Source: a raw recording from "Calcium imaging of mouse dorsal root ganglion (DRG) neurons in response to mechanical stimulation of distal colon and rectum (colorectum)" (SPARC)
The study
The authors record from mouse dorsal root ganglia (DRG) still connected to the distal colon and rectum, to characterise how the sensory neurons serving this region respond to mechanical and chemical stimuli and where they lie. Colorectum, spinal nerves and T12 to S1 ganglia are kept ex vivo in 32–34°C Krebs solution.

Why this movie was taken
It is one of many recordings made across ganglia, mice and stimuli, not chosen for what it shows. It films the L1 ganglion of mouse 20200910 (saline group); the file name indicates graded colorectal distension (steps from 15 to 60 mmHg). VGLUT2 sensory neurons express GCaMP6f (brighter when calcium rises). Only a small share of a ganglion's neurons serve the colon. Widefield. Left: fluorescence as deposited, reduced in size. Right: same field, aligned, each spot's rise over baseline relative to its surroundings (black none, white 6%), lightly smoothed; it hides field-wide changes, and focus shifts, movement, debris or dust can light it up. 106 frames, 2 kept of every 211, so brief events can be missed. No time stamps (complete recordings in this series last about 30 to 35 s); stimulus onset and scale not recorded.

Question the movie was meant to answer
Do any neurons in this ganglion change their calcium signal during colorectal distension, and if so which, when and for how long?

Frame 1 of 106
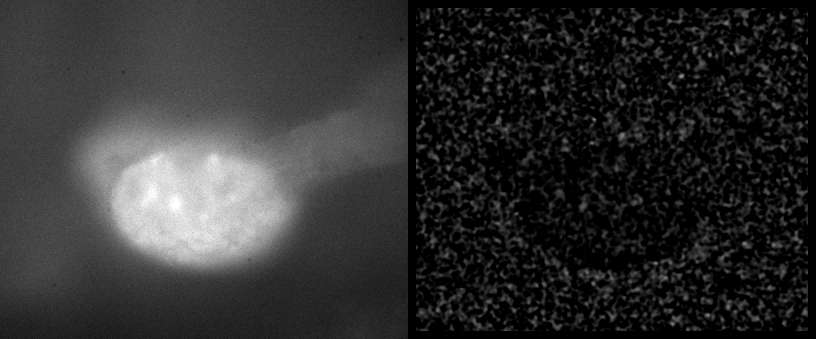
The L1 dorsal root ganglion holds the cell bodies of sensory neurons, each with one axon branch running to the periphery and another to the spinal cord. Here it is a bright oval packed with GCaMP6f-expressing VGLUT2 neurons, and a paler cord, probably nerve or root carrying their axons, leaves one end. Colonic neurons at this level send their axons through the splanchnic nerves (PMC6288476). Work on visceral afferents indicates that stretching the wall opens mechanically gated channels in the endings and sets off action potentials. When spikes invade the soma, voltage-gated calcium channels open and GCaMP6f brightens; in colorectal DRG neurons it usually returns to baseline within 1 to 2 s (PMC6513768). Graded distension therefore asks which somata are driven, from what pressure, and whether they fire briefly or throughout. Only a small share of the ganglion serves the colon, so at most a few scattered cells should respond.

For now no neuron is clearly active. In the rise-over-baseline view, only the cells with the brightest resting fluorescence show faint patches, barely clear of the grain, and one frame cannot say whether that is calcium or a small difference in position or focus. A calcium change shared by the whole ganglion would be hidden in that view.

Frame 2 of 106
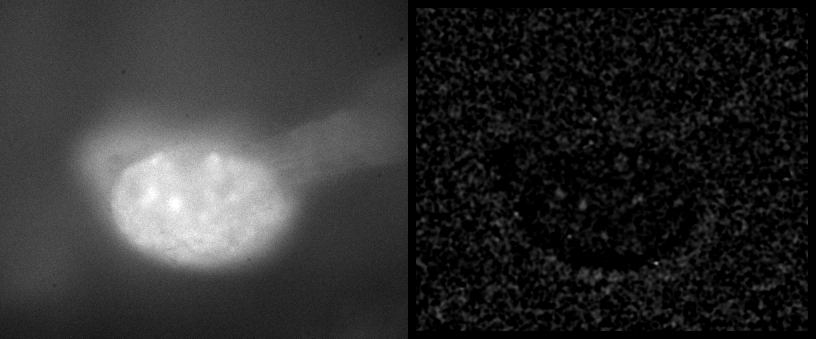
No neuron can yet be called activated by distension. The ganglion's raw fluorescence is essentially unchanged, and no cell body brightens clearly above its neighbours, as would be expected if a colonic afferent were firing a train of spikes.

The faint, roughly soma-sized patches over the brightest cells stand out more mainly because the grain has become finer. Several unrelated neurons firing weakly together is possible. More likely, the ganglion now sits in a slightly different position or focus from the one the baseline represents: the brightest spots look a little raised together, and the ganglion's lower margin is dark relative to the tissue just outside it. The sharpest point, on that margin, is much smaller than a soma and lies by a dark speck, so it is probably debris. A true response should grow in one cell and then decay while its neighbours stay flat.

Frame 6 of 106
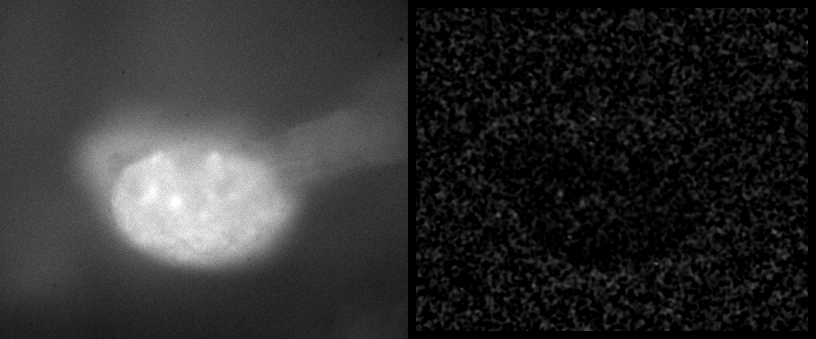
The neurons of the L1 ganglion still give no sign of being driven by distension, but the ganglion itself begins to move. It holds still until about the fourth frame and then slides by roughly a tenth of a soma diameter in the last two, about half a second if the recording lasts the usual 30 to 35 s. The faint patches over the brightest cells fade as it goes.

What argues against those patches having been firing is that non-neuronal features fade in step with them: the darkened rim along the ganglion's lower margin, the lighter band outside it and the sharp debris-like point. Calcium entry through a soma's channels would not change the ganglion's outline, whereas a shift of the tissue changes all of these together. The start of a distension, pulling on the ganglion through its attached nerves, could produce such a shift, but so could bath flow or handling. No soma brightens with it.

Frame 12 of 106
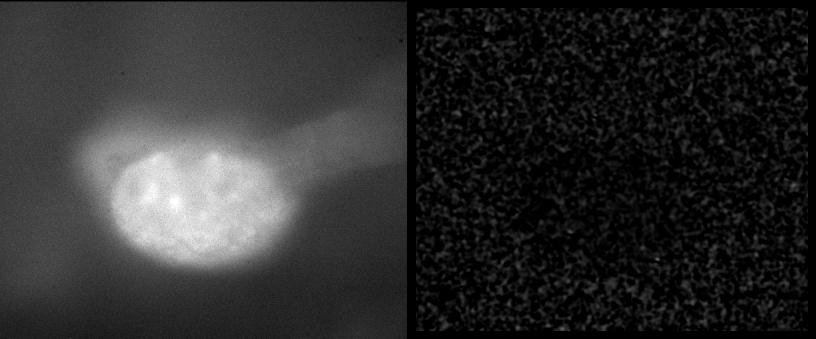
The L1 neurons stay at resting calcium while the ganglion is drawn slightly aside and held there. Over these roughly two seconds, assuming the usual recording length, it completes a shift of about a seventh of a soma diameter in the first two frames and then stays put. The last traces over the bright cells sink into the grain, and no soma takes their place. The dust-like points briefly split into pairs as the tissue slides past them.

A movement that stops and is held fits a maintained pull better than tissue wobbling in bath flow. A mild distension transmitted along the nerves is a plausible source, though the frames do not show the gut. The grain is weakest over the ganglion, where its bright indicator gives a cleaner signal, so a soma-sized rise of a few per cent in a superficial neuron should be visible. A deep cell, or one firing only a few spikes, could still be lost in the out-of-focus glow of its neighbours. If the gut is now stretched, no visible neuron here is strongly driven by it.

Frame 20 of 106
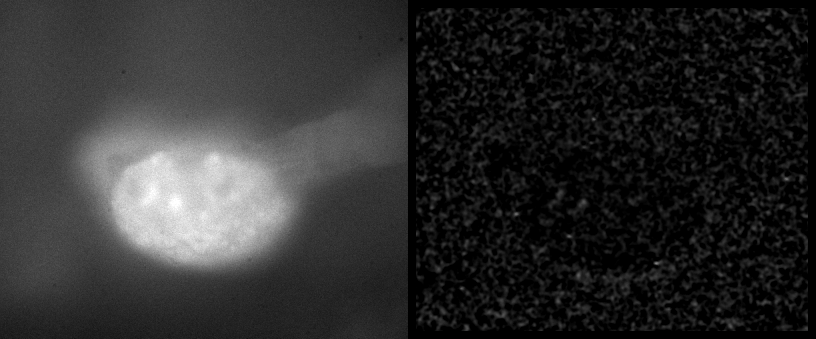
The ganglion is released after a sustained, small displacement, and its L1 neurons have stayed at resting calcium throughout. It keeps its shifted position for about two seconds of this interval, roughly three and a half seconds in all if the recording has the usual length. It then returns within a single frame, about a third of a second. The faint patches come back over the same bright cells at that moment, together with the pale band just outside the lower margin and the debris-like point. They therefore probably mark the ganglion's resting position and are not cells starting to fire.

Quick onset, steady hold and abrupt release suggest that something pulled on the tissue and let go, such as a distension step or a gut contraction acting through the attached nerves. If this was a distension step, it passed without visibly recruiting any neuron here. Weak firing in the bright cells is not excluded, but it would have to begin exactly when the tissue moves.

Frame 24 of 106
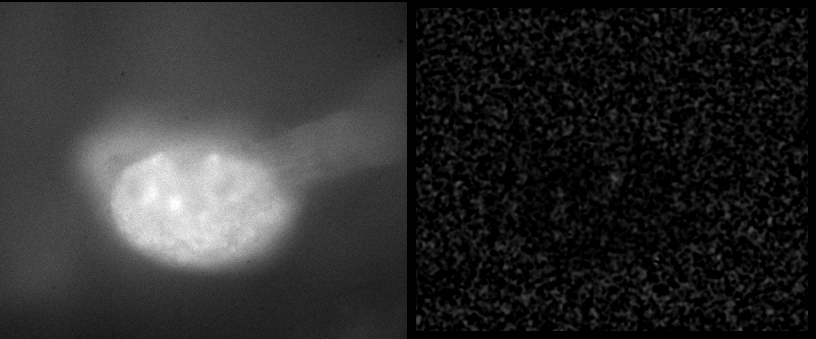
One neuron in the upper middle of the ganglion may be starting to respond as the ganglion is pulled aside again. The L1 neurons stay at resting calcium, and the ganglion at its resting position, for about a second, assuming the usual recording length. In the last frame the ganglion is displaced a second time and a blank strip opens along the field's edge. In that same frame a faint, roughly soma-sized rise of about 1 per cent becomes clear just below one of the upper bright cells, while the patches over the bright cells fade with the pale band outside the margin.

The timing cuts both ways. A stretch-sensitive colonic afferent could fire at the onset of distension if the gut is what pulls the ganglion. Movement could also light up a spot, although the bright cells are dimming with this shift, and the displacement before it left this place flat. It is only a candidate. If a neuron has begun firing, its soma should stay bright in place and then decay on its own schedule.

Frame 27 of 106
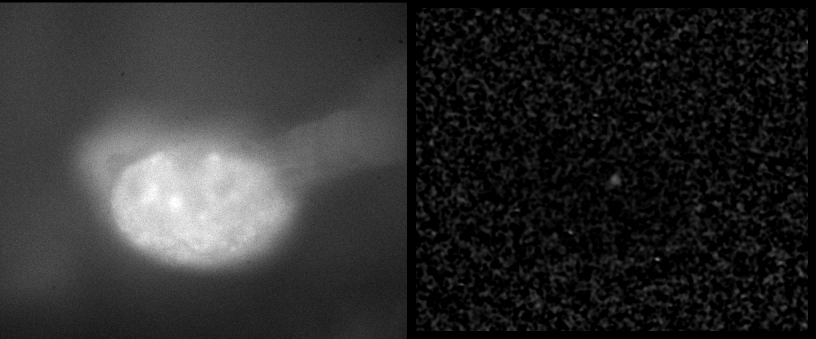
One neuron in the upper middle of the ganglion is now probably firing. The candidate soma stays in place and holds a compact rise of between 1 and 2 per cent for about a second while the neighbouring somata stay flat or dim. Most of the rise arrived in its first frame or two, within about half a second, and it has since been roughly maintained. GCaMP6f should decay after one or two spikes, so a rise held this long suggests several spikes that keep replacing the calcium the soma clears. The small size could reflect low-rate firing, or a deeper cell diluted by its neighbours' glow.

The firing begins with the second displacement of the ganglion, and dust-like points on the lower margin and outside the tissue show that the tissue is still shifted. Movement falls short as an explanation: the bright cells lose signal when the ganglion shifts, whereas this soma gains it. A colonic afferent excited by the onset of stretch is plausible, but traction on its axon or a coincident spontaneous train remains possible.

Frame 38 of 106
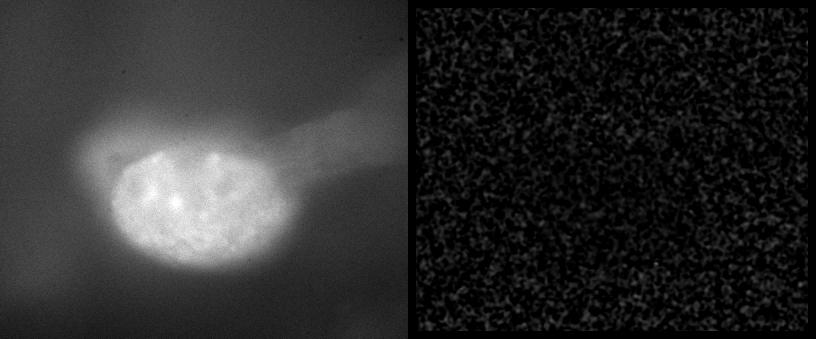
The neuron in the upper middle of the ganglion stops firing while the ganglion is still held aside, and its calcium returns to baseline. The soma's rise lasts one more frame, loses about two-thirds of its size over the next two, and is nearly lost in the grain within about a second, assuming the usual recording length. A fainter remainder may linger for another second. That is a plausible GCaMP6f decay once spikes stop and the cell pumps and buffers its calcium away.

The decay strengthens the case for real activity, because the displacement persists for almost three seconds after the peak and ends abruptly only in the last frame. A focus change should have lasted as long as the shift. A train of roughly two seconds at the start of a longer pull resembles a rapidly adapting afferent. In other work, splanchnic mesenteric afferents often adapt rapidly to distension, and splanchnic muscular afferents adapt faster than pelvic ones (PMC6288476). Without the pressure record, a spontaneous train fits too. No other soma joins in.

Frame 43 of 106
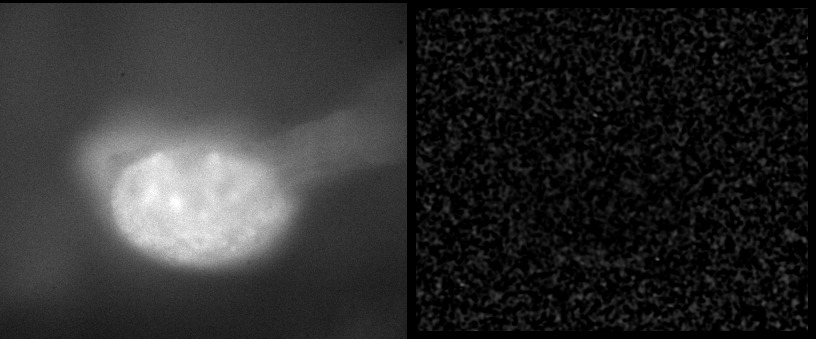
The L1 neurons are back at resting calcium with the ganglion in its resting position, and none starts to fire over about a second and a half, assuming the usual recording length. The upper-middle neuron that gave the brief rise stays flat. If it is a stretch-sensitive afferent, nothing is now exciting it; if its train was spontaneous, it has simply not recurred.

One of the cells with bright resting fluorescence shows a faint patch midway, as it did at earlier returns to this position, so it is better explained by position than by firing. In the last frame the ganglion is abruptly displaced a third time: a faint band returns along the lower margin and a blank strip opens at the field's edge. No soma brightens in that frame. The upper-middle neuron, which lit up in the first frame of the second displacement, does not do so now. An onset that is at least as large therefore does not by itself produce a cell-sized rise, which favours real firing in the earlier event.

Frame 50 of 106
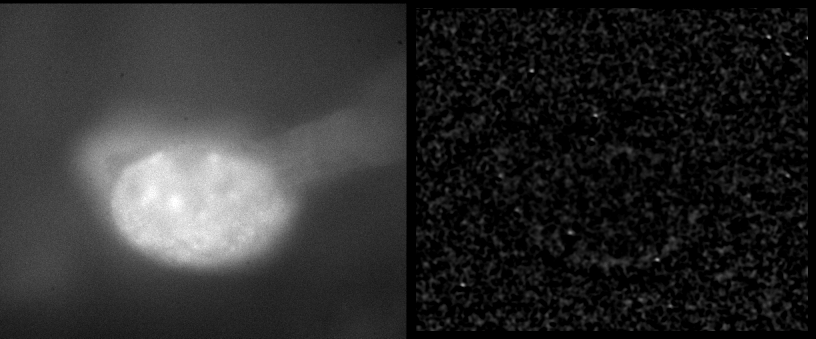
The L1 neurons stay at resting calcium while the ganglion is held in its third displacement. Nearly all of the shift was made in one frame, about a third of a second, and the tissue then creeps only a little further over these two seconds or so, assuming the usual recording length. It now lies about a fifth of a soma diameter from rest, further than in the two earlier displacements. The upper-middle neuron does not fire again.

Sharp points strengthen together inside the ganglion, on its lower margin and well outside it. Those outside sit beside dark specks where there are no cell bodies, so stationary dust left behind by the moving tissue explains them and, by the same timing, the small point in the lower ganglion. A faint band along the lower margin and an arc over the upper bright cell trace outlines and do not fill somata. A sudden, held pull that grows from one episode to the next is what graded inflation of the gut would transmit through the nerves, and bath drift explains it poorly. If so, a stronger stretch is not visibly recruiting any neuron.

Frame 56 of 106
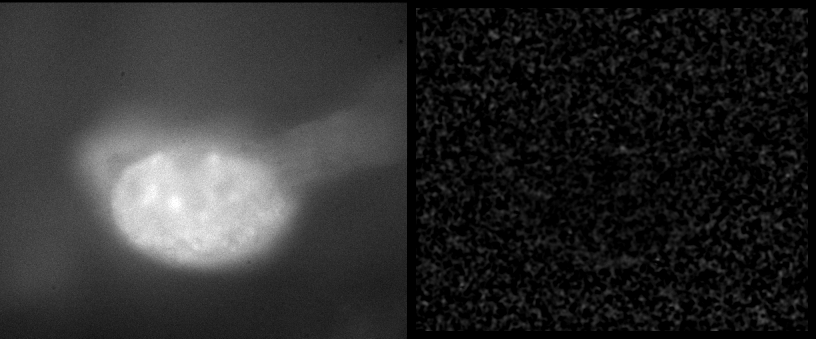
The L1 neurons stay at resting calcium while the ganglion is held aside for most of another two seconds, assuming the usual recording length, and then starts to return. The rim along the lower margin and the sharp points inside and outside the ganglion persist through the hold. They fade together in the last frame, when the tissue has come almost half-way back. No cell's calcium signal would fade in step with specks lying outside the tissue, so this confirms that the small point in the lower ganglion was dust, not an afferent.

The third displacement has lasted about four seconds, with a sharp start and a sharp end. Its resemblance to the two before it argues for a repeated, timed pull, most simply successive distension steps, although a rhythmic gut contraction would also recur. A weak trace remains by the bright cell at the upper edge, but it was part of the arc and is barely above the grain. The upper-middle neuron does not fire again, so its single train of spikes remains the only probable response.

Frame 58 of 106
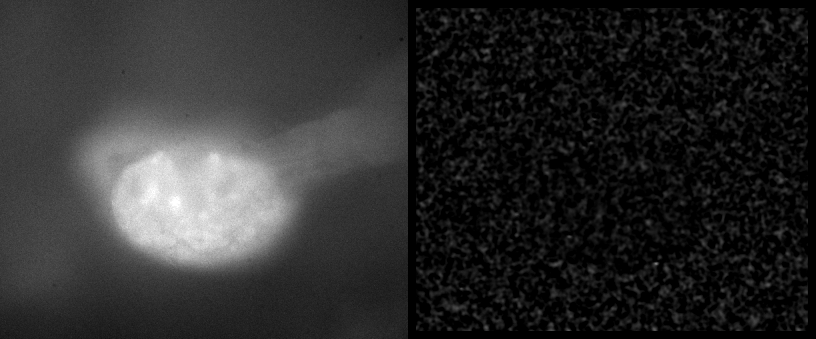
The ganglion completes its return to the resting position, and no L1 neuron clearly fires over this short interval, roughly two-thirds of a second if the recording has the usual length. The weak trace beside the bright cell at the upper edge disappears within one frame, at the same time as the faint rim along the lower margin. That shared timing ties it to the ganglion's movement and not to a neuron, because GCaMP6f in a soma would usually fade over several frames and without regard to the tissue's outline.

As at earlier returns, very faint patches reappear over bright cells. Another lies in a soma-sized area just beyond the upper bright cell, on the side away from the neuron that fired earlier. None is far above the grain, and all arrive with the change of position, so they are weak evidence for firing. The upper-middle neuron remains flat; if it is a colonic afferent, the end of the third pull does not excite it visibly.

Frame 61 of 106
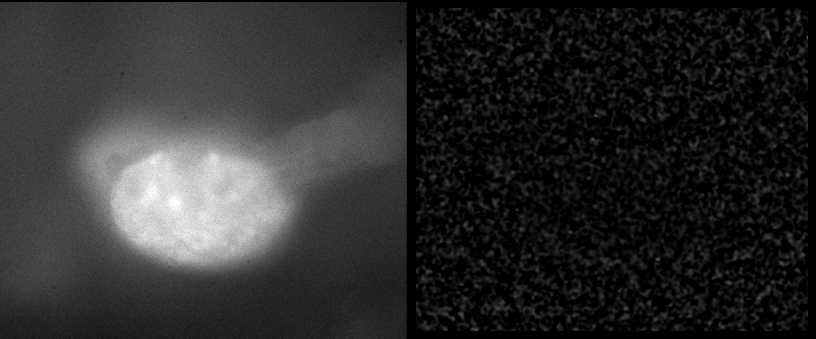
The L1 neurons show no clear firing for about another second, assuming the usual recording length. The ganglion rests for most of it and then begins a fourth displacement in the last frame, when a blank strip opens along one edge of the field and the dust-like point on the lower margin splits into a faint pair. The very faint patch beyond the upper bright cell fades as the tissue moves off, as do those over the bright cells.

The upper-middle neuron does not respond to this onset, although it lit up within a frame of the second one. Its train therefore does not simply accompany every pull, which favours firing over a movement artefact but also weakens the idea of a neuron that reports each stretch.

The pauses between displacements are brief and similar, about a second and a half each. If the displacements follow distension steps, this was a gap between steps, and the quiet here says nothing about slowly adapting afferents.

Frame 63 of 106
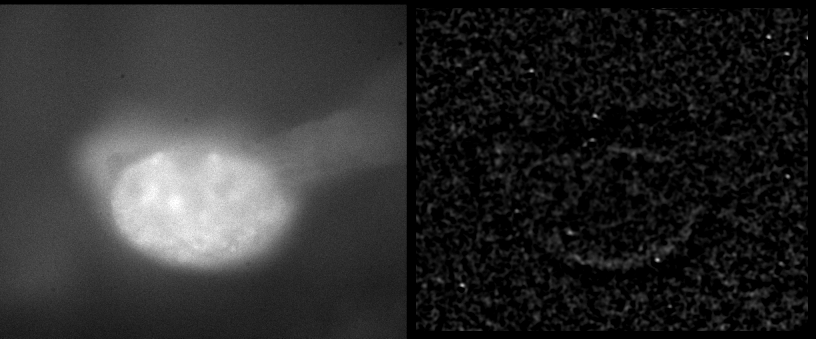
The ganglion is drawn aside for the fourth time, further than before, and its neurons stay at resting calcium. Within about two-thirds of a second, assuming the usual recording length, it lies more than a quarter of a soma diameter from rest. Most of the movement made here comes in the first of these two steps. The same dust-like points light up in the lower ganglion, on its margin and beside dark specks outside the tissue, so they again mark movement and not recruited afferents.

The lower rim and the arc over the upper bright cell return more strongly, as expected for a larger shift, and slight refocusing or deformation may add to them. The growth from each displacement to the next fits a graded pull, as rising pressure in the gut would give. The upper-middle neuron stays flat through the largest shift so far. An afferent that codes pressure in its firing should respond more at higher pressure, so this neuron, if driven by distension at all, is probably not of that kind.

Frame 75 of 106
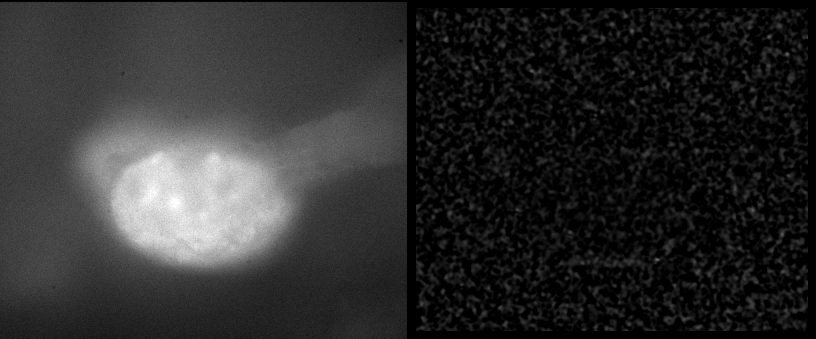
The L1 ganglion is held in its largest displacement for more than three seconds of this interval, assuming the usual recording length, and is mostly released within about a third of a second. No neuron is clearly recruited. The lower rim, the arc over the upper bright cell and the dust points outside the tissue persist and then nearly vanish together; calcium in separate somata would decay at its own pace.

The ganglion has now been pulled aside four times, for about four seconds each, with pauses of about a second and a half and a larger shift each time, from about an eighth to a third of a soma diameter. Published work with this type of preparation used four distension steps of 5 s, at 15, 30, 45 and 60 mmHg (PMC6513768). The ganglion is therefore probably reporting those steps through its nerves, although no pressure trace confirms it. If so, no visible neuron fired strongly throughout any step, including the highest.

A faint streak below the arc lies on the far side of the upper bright cell from the neuron that fired, so it does not belong to that neuron, which stays flat or slightly dim.

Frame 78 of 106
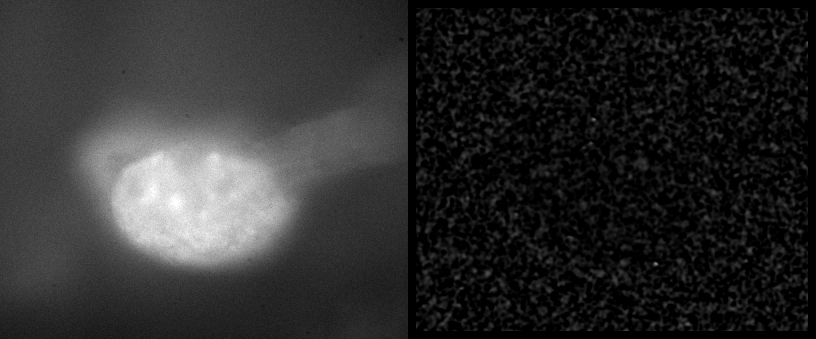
A second L1 neuron may be starting to brighten, but the evidence is still weak. A faint, broad, roughly soma-sized patch emerges beside the bright cell at the upper edge, and it is not the neuron that fired earlier: it lies on the other side of that bright cell, about two soma diameters away. Its rise reaches about 1 per cent over this second or so, assuming the usual recording length. The earlier neuron stays at resting calcium.

The patch begins as the ganglion is released from its largest displacement. A faint one showed in the same place after the third release, so part of the rise probably belongs to the resting position, as it does for the bright cells. It is now slightly stronger than then. An afferent can fire when stretch ends, and a neuron can stay active after a strong stretch, but neither is established here. If spikes are adding calcium in this soma, it should keep brightening beyond its earlier resting level.

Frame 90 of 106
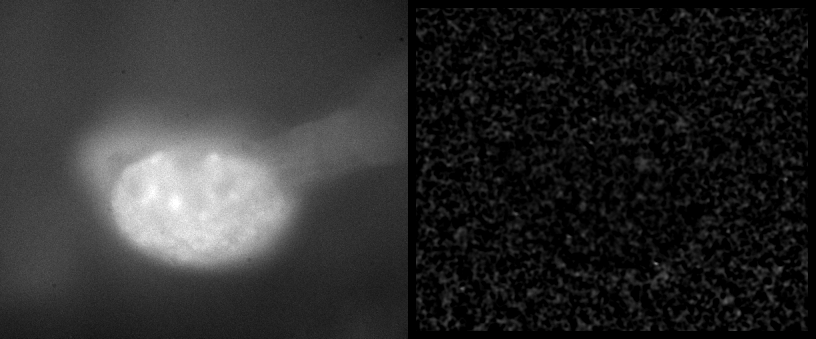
The second neuron, beyond the upper bright cell, may be firing weakly. Its soma-sized rise climbs slightly for the first half-second or so and then mostly stays between 1 and 1.5 per cent for the rest of these three and a half seconds, assuming the usual recording length. The neuron that gave the earlier train remains at resting calcium, and no other soma clearly joins in.

GCaMP6f would usually have decayed from a single brief train by now, so a calcium signal would need repeated spikes at a low rate, each topping up what the soma is clearing. Movement explains this less well than before: the ganglion lies almost exactly where it rested between the displacements and looks equally sharp, yet this cell is brighter than it was then. Slower explanations remain, such as uneven bleaching between neighbours or a local change in tissue shape. If the stretch has ended, this would be activity that outlasts it, not a response held during it.

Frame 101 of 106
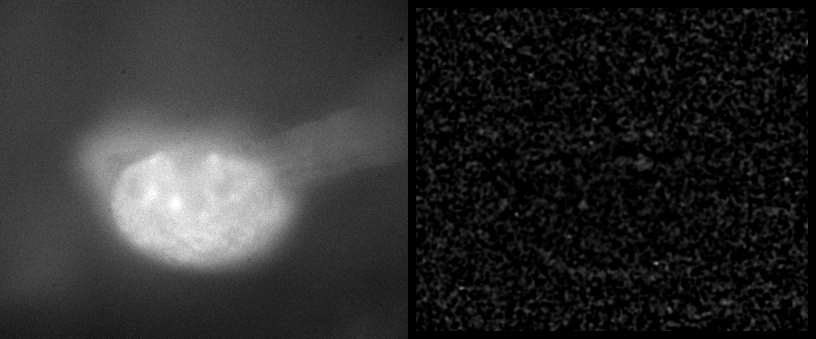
The second neuron may still be firing at a low rate, because its faint, soma-sized rise stays in place for another three seconds or so, assuming the usual recording length. It wavers between about 1 and 2 per cent with no sustained climb or decay, so calcium entry would have to roughly match clearance, as in weak tonic firing. The neuron that gave the earlier train, on the other side of the upper bright cell, stays at resting calcium.

The rise does not follow the band along the lower margin, which comes and goes, and the ganglion is not displaced again. The marginal dust point probably persists because the tissue is staying in its resting position, so it is not a sign of fresh movement. The plateau argues against simple bleaching, which would make the difference between neighbours grow steadily, but does not exclude a local change in tissue shape. The brightest cell's trace is of the size seen at earlier rests, so position explains it. Without a pressure record, an after-effect of distension remains unproven.

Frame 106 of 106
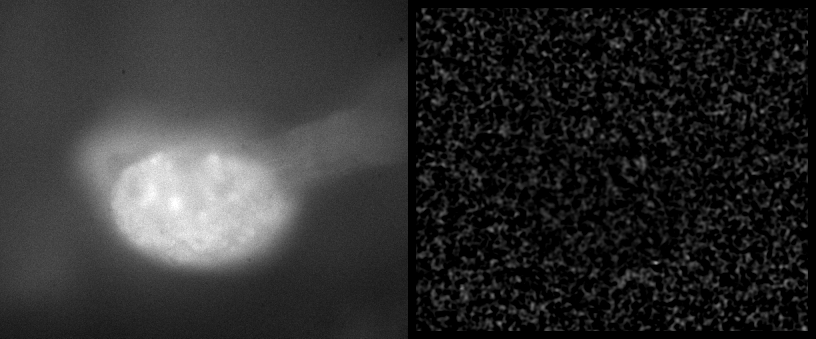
The second neuron ends the recording without clearly switching off. Its faint, soma-sized rise stays above 1 per cent for most of this last second and a half or so, assuming the usual recording length, and no other soma joins it. In the final frame it is barely separable from grain that coarsens across the whole field, including outside the tissue. That is a noisier image, so it shows neither calcium clearance nor new firing.

The late rise has therefore lasted roughly nine seconds, reaching a plateau within its first second or two and showing no decay. Weak tonic firing after the last release would fit, as would a slow optical change confined to that spot. The return of the ganglion to its resting position alone fits less well, because the same position gave a weaker signal before.

Overall, one neuron probably fired a single train of about two seconds, starting with the second of four graded displacements, and a different neuron may have been weakly active after the fourth. The displacements probably mark the distension steps, but no visible cell followed all of them, which is plausible if few neurons here serve the colon.

